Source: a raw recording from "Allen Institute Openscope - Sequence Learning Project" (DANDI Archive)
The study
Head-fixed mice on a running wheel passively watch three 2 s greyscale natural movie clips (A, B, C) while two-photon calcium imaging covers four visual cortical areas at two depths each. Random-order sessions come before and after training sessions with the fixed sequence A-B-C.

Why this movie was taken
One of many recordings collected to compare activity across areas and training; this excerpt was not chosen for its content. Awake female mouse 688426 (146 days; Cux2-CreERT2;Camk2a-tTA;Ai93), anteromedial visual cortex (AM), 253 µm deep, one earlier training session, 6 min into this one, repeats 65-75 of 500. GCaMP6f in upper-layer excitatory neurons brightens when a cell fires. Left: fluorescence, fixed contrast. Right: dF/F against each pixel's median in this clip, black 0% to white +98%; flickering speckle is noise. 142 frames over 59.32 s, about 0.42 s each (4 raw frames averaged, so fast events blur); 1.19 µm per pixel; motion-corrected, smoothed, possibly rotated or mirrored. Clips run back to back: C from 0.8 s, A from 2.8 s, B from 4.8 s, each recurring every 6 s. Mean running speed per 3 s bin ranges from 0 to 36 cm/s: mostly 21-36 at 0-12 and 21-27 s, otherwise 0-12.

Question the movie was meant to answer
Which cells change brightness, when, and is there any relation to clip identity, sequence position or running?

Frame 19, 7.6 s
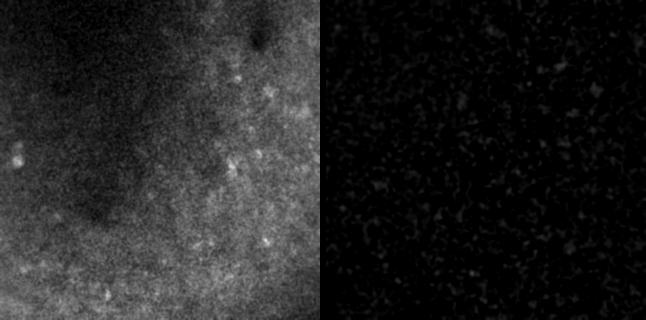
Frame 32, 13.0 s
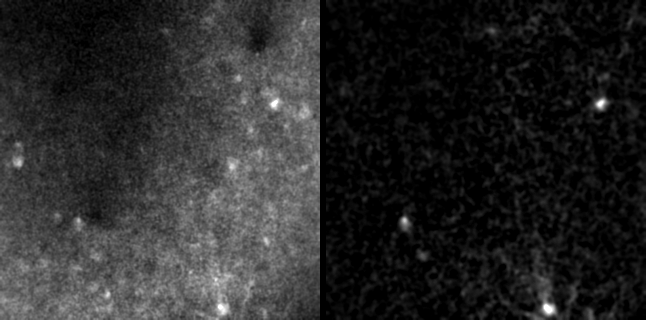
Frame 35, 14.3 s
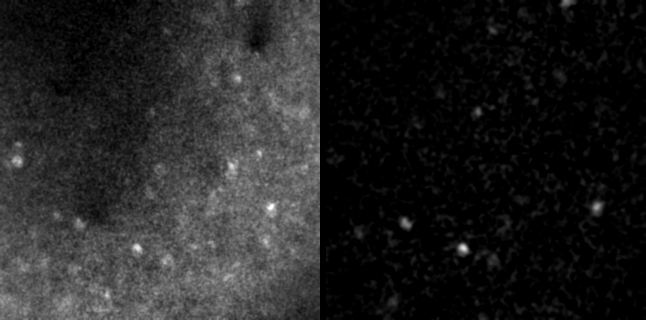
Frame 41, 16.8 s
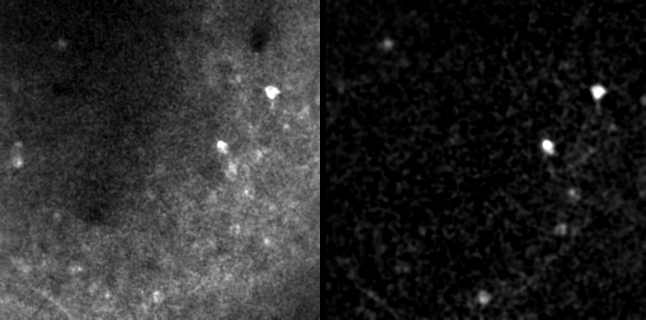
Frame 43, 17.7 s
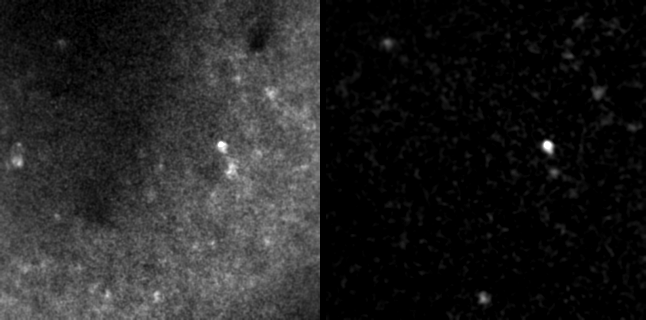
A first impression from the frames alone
A C-preferring neuron fires at two different moments of the clip. Frames and notes: the soma lights in nine of ten C presentations and only once outside C, at 40.0 s. Its onset within C is not fixed. It is early (about 0.4-0.8 s) at 7.2, 13.5 and about 43 s, and near the end of C at about 2, 26, 50.5 and 56.4 s, with weak late signals in the fourth and seventh C. Inference: clip C may hold two features that drive the cell, with eye position or state choosing which one succeeds. Clip C may instead raise excitability for 2 s while spike timing is left to local input. The first gives two timing peaks, the second a broad spread. The notes report reliability but leave the split timing unexplained.

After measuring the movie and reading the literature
One neuron marks two moments of one clip
In three one-minute recordings from one mouse, over seven days, what appears to be the same visual-cortex cell fired 16 of its 17 detected times during one two-second film clip, always about 0.2 or about 1.4 seconds into it, and often skipped one or both moments.

The first reader saw one AM cell prefer clip C yet fire at two different times within it. The pixels bear this out. Here the soma brightens in nine of ten C presentations, with one clear event outside C. Three responses start 0.1-0.35 s into the clip, six at about 1.3-1.55 s, and the sixth presentation is silent. Injected events are recovered equally at all clip phases, and the clusters survive changes of ROI, decay time and threshold apart from one stray component at 1.02 s. Early and late signals come from the same spot.

Averaging four raw frames blurs onsets to about 0.1 s but cannot open a 0.9 s gap. Each spot is a round soma above local background, and the two-panel display was not relied on for timing. Overlap in depth within the optical section remains possible. The excerpt holds 10 of 500 repeats, so proportions are rough.

The decisive test was other days. An active soma lies 1.0-1.5 px from the registered position in two further recordings. In random order before training it fired in four of seven C presentations, two early and two late. Two days after this movie it fired clearly in three of ten, late in all three, with an early event too in one and a weak one in another. None of eight scored events fell outside C. Pooled, sixteen of seventeen events lie in C, six early and ten late (gap p about 0.0008). The held-out events alone give a gap p of only 0.04, and eleven of 27 C presentations gave no clear response.

This supports two effective moments in C over loosely timed excitability, for this one cell. Training and fixed order are not needed, since early events followed grey as well as B. It does not support the further idea that state or gaze chooses one moment. Both can occur together; running does not separate early from late, though it may affect response size (p 0.013 held out, 0.21 here, post hoc). Gaze and image features could not be tested.

The biology is familiar. Xia and colleagues describe V1 neurons firing stochastically in several precisely timed episodes whose rates vary separately; related results are in checks. No report on this dataset was found. What is left is a well-replicated single AM example, and the open question of what decides which moment succeeds.

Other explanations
1. C raises excitability for 2 s and spike time is left to local input. Predicts a broad spread; the 0.88 s gap and its recurrence argue against it. About 6%.
2. Generic clip-onset or B-offset response. In these movies no early event at A or B onset, nor after B-to-grey or C-to-grey; early events follow grey-to-C and B-to-C. A response to C's first image remains possible and is one form of the favoured account. Generic form about 3%.
3. Two overlapping cells. Centroids coincide within 2-3 px and both times recur at one spot in three sessions; overlap in depth, with both cells C-selective, cannot be excluded. About 5%.
4. Wrong match across days. Position match is unlikely by chance and C preference recurs; shape alone could not prove it. About 3%, and it would leave this movie's result standing.
5. Clock jitter or spliced frames. Both moments occur in one presentation, and the pipeline shows tight locking elsewhere. Below 1%.
6. Strict early/late exclusion. This movie 0 of 10 with both, p 0.033; rec_16015416 opposite, 2 of 3 responding presentations with both, p 0.067. Not supported across sessions.
7. Stochastic success of each moment, perhaps with shared gain: compatible with all the data and my default for what varies.

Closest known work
Nearest: PMC8397750 (opened, passages read): mouse V1, repeated natural movies over weeks; neurons spike stochastically in a few well-timed 'episodes', usually several per neuron, stable in time, with rates of different episodes varying separately. Same phenomenon; differs in area (V1, not AM) and in population statistics. Left as new: only one AM cell with two moments in a 2 s clip, in random order before training and in fixed order after.
PMC8397766 (opened, passages read): V1; most movie-responsive neurons have more than one response event (about 2.4 in 30 s), and single events grow or decay over sessions; drift not explained by eye movement.
PMC10619982 (opened, passages read): movie-fields; AM-PM cells average 6.3 per movie. Same area group; electrophysiology; the passages read do not show which field succeeds on which trial.
PMC8967903 (listing only, not opened): locomotion effects across mouse visual areas; a lead for the running association.

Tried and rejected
Two-cell overlap (centroids); mid-clip detection hole (injection); dependence on ROI size, decay time or threshold; running as selector of early versus late (p 0.44); strict exclusivity (contradicted by rec_16015416). Population state: mean activity of other ROIs did not obviously separate early from late trials (by eye only). Population timing: many events just after C onset in the random-order session (17 in the first 0.25 s) and in the LM mouse (19), but no such peak in this movie, so no shared feature is claimed.

